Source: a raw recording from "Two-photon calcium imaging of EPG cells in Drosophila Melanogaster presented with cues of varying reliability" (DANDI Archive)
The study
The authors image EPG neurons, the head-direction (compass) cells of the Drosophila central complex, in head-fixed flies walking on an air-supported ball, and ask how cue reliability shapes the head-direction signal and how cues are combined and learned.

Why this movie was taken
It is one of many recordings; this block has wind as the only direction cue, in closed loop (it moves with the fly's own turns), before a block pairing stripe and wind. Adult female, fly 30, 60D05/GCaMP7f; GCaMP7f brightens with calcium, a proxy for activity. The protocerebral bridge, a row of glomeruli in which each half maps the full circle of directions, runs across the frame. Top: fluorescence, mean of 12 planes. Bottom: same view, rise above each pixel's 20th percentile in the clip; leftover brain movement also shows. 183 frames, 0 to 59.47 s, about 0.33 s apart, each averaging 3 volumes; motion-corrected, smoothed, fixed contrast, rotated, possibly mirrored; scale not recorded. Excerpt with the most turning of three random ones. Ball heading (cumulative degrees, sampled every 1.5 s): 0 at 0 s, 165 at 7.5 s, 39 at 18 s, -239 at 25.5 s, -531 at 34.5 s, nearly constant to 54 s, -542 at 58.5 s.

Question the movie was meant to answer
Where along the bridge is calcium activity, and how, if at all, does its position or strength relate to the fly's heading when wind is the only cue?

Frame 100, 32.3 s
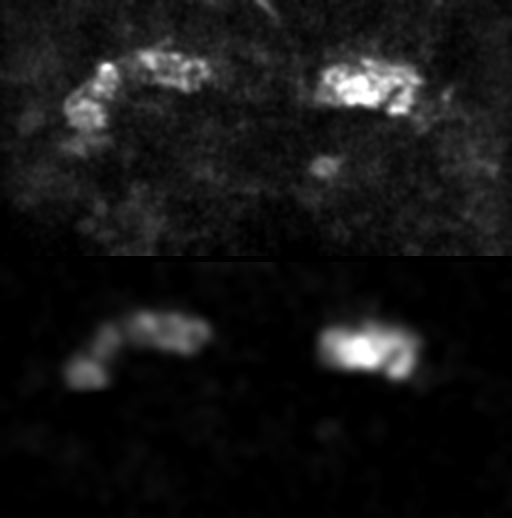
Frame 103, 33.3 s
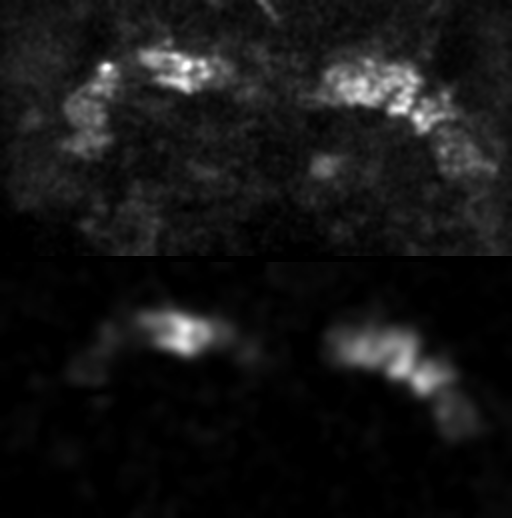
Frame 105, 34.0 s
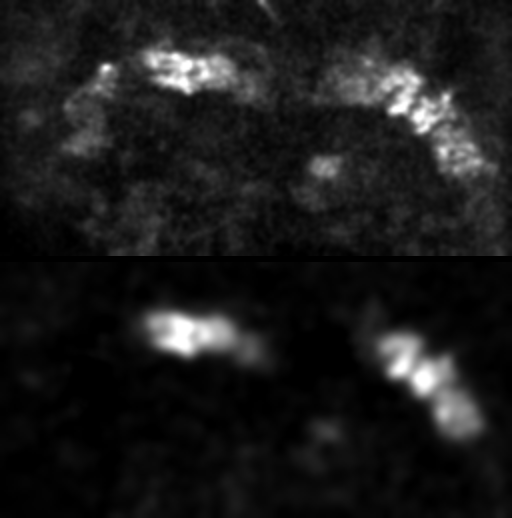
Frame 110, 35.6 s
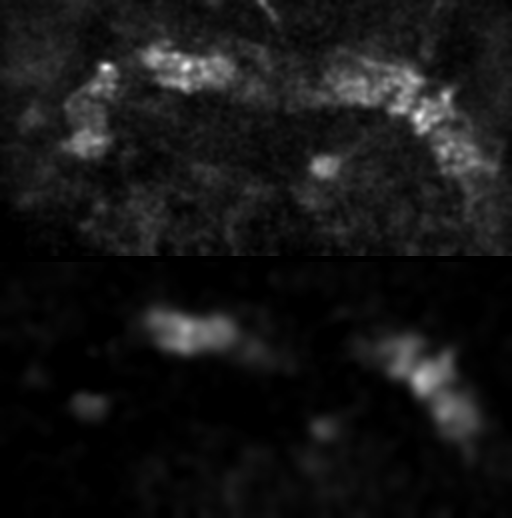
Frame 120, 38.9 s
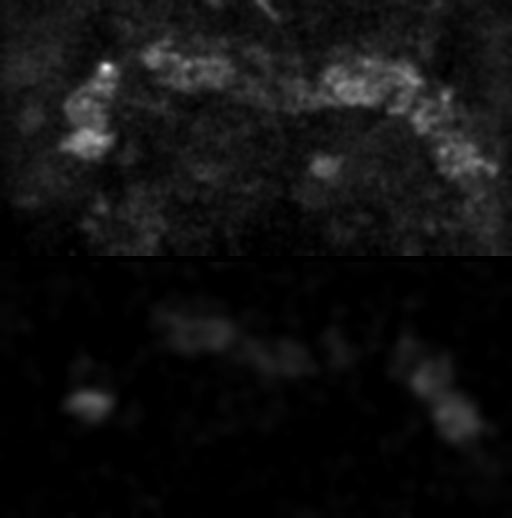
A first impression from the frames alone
The bump keeps moving about two glomeruli toward heading after the fly has stopped turning. Seen: from 34.6 s, with heading constant from 34.5 s, the left outermost EPG glomerulus gains calcium while the left inner group and right outer peak lose it. The right far-outer glomerulus catches up with its inner neighbour by about 38.9 s. The notes estimate that the gap shrinks from about 90 to 35 degrees by 38.9 s and is closed by about 40 s. A rising glomerulus cannot come from decay alone. Inference: either wind pulls the bump, turn signals are integrated late, or the wind source itself lagged the ball in the fast turn and the bump followed the real wind. The last possibility is not addressed in the notes and would turn an apparent neural lag into accurate tracking.

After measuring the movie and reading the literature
Fly compass settles late after one fast turn
At one of five stops after a fast turn, a fly's brain compass signal was about 110 degrees off and shifted to the correct direction over five to nine seconds while the fly was not turning; whether the wind caused this is untested.

This is one event, seen at one of five stops after a fast turn, and the tests that would name its cause cannot be run on these clips. With wind always in closed loop, wind angle and the fly's summed turns are the same variable; no clip has the wind off or the nozzle angle.

The event itself is clear. When this fly ended a fast turn by 34.5 s, its compass signal pointed about 109° from the heading-predicted place. Over the next five seconds, with the ball not turning, the left outermost and both innermost glomeruli brightened while the old peak faded. The error fell to 18° by 39-40 s and to 2-12° after 43 s. Both halves of the bridge show it, as does decoding with slow-only tuning or with indicator decay removed, though slow-only tuning leaves 15-25° late on. When the ball turned again at 55 s, strong activity appeared within about 14° of heading.

Simple artefacts do not explain it. In-plane shift is at most 0.3 px, most glomeruli darken faster when the bump leaves during walking, and activity falls and rises with the ball. The mean of 12 planes hides depth shifts, which I could not test. The excerpt was picked for much turning, so large lags are over-represented.

Whether activity slides is open. A fading old pattern plus a growing new one leaves about 2% unexplained, a single moving pattern 4-7%. The mixture has more freedom, so this only leans toward replacement.

My preferred cause is under-rotation in fast turns plus a slow pull toward the wind-linked direction, at about 45%. An earlier fast turn in this movie opened a similar gap that closed in about four seconds, and fly 42's activity made about one revolution for two of the ball. Against it, three stops in two other wind flies and the other stop of this fly show no large catch-up (pattern correlation 0.82-0.97, against 0.32 here). Models with a pull fit only slightly better than one without.

A lagging nozzle is unlikely: Methods give about 0.4 s for 120°. Late turn signals are unlikely given delays near 0.13 s. Relaxation to a favoured place in a dimming network remains a real rival.

The nearest paper opened is the source, PMC12321575. It excludes immobility from its accuracy measure and calls the bump stable when the fly is not moving. I found no mention of this catch-up there. What is new is a single example.

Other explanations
1. Replacement: old packet fades while a new one grows at the right place. About 60% as a description of the form, compatible with several causes. For: mixing the start and end patterns leaves 1.7-2.1% unexplained, a single moving template 3.8-7.1%. The mixture has one more free weight and templates from the same stretch, so this is suggestive only; in the earlier fast turn, a moving case, the mixture leaves 3.1-6.1%.
2. Activity relaxes to a preferred place as it fades: about 20%. For: strength falls about fourfold meanwhile; one event; the endpoint could match heading by chance (within 20°, about 1 in 9). Against: it brightens there again at 55 s.
3. Late integration of turn signals: about 10%. Against: P-EN spiking lags rotation by about 0.13 s (PMC5440168); slow turns are followed closely; best regression lag is 1 s here, 0.25-0.75 s elsewhere. For: the final position equals total rotation.
4. Wind nozzle lagged and activity tracked the real wind: about 10%. Against: Methods give about 0.4 s for 120°, about 300°/s against a mean of 86°/s. For: nozzle angle is not in the clip; a slow command queue is not excluded.
5. Depth shift or projection at the stop: about 5%, not testable here.
6. Indicator decay, in-plane motion, saturation or clock offset: about 3%, tested and unsupported.
7. Ball-tracking error: about 5%; would not explain a shift after the stop.

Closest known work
PMC12321575 (opened in parts), the nearest: same data set and wind rig; cue shifts can move the bump, and inhibitory ring-neuron input is modelled as pushing it. Differs: imposed shifts, block averages, immobility excluded. Left as new: one correction of about 90° over 5-9 s with the fly not turning and activity dimming.
PMC5440168 (opened by keyword): turn-cell circuit for integrating angular velocity; P-EN lag about 0.13 s. No seconds-long correction at rest in the passages read.
PMC9286743 (opened by keyword): model with a velocity limit on path integration from delays or saturation; same idea of under-rotation, no wind.
PMC9729112 (opened by keyword): compass amplitude is higher with higher rotational speed; fits the dimming.
PMC10060160 and PMC11365315 (search abstracts only): mouse drift and reorientation; cue-conflict model.
Okubo and colleagues (2020) on wind and the compass: recalled from memory, not found by search, not read.

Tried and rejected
Slow indicator decay: against it are faster decays elsewhere (with R8 and R9 slower), rising glomeruli, and deconvolution. In-plane movement: at most 0.3 px. Clock offset: activity falls and rises with ball stop and start. One-sided effect: both halves show it. Tuning bias from the fast turn: slow-only tuning gives a similar course but leaves 15-25° at 43-53.5 s. Slide versus replacement: rank-2 factorisation leaves 1.5%, rank 3 0.9%; mixture beats single template; leans to replacement, not decisive. Repeat at other stops: failed, 0 of 4. My decoder on fly 31 wandered from heading after about 33 s and was not used; a drift in fly 43 at very low amplitude (114 to about 65°, 24-41 s, toward heading 61°) is not counted.

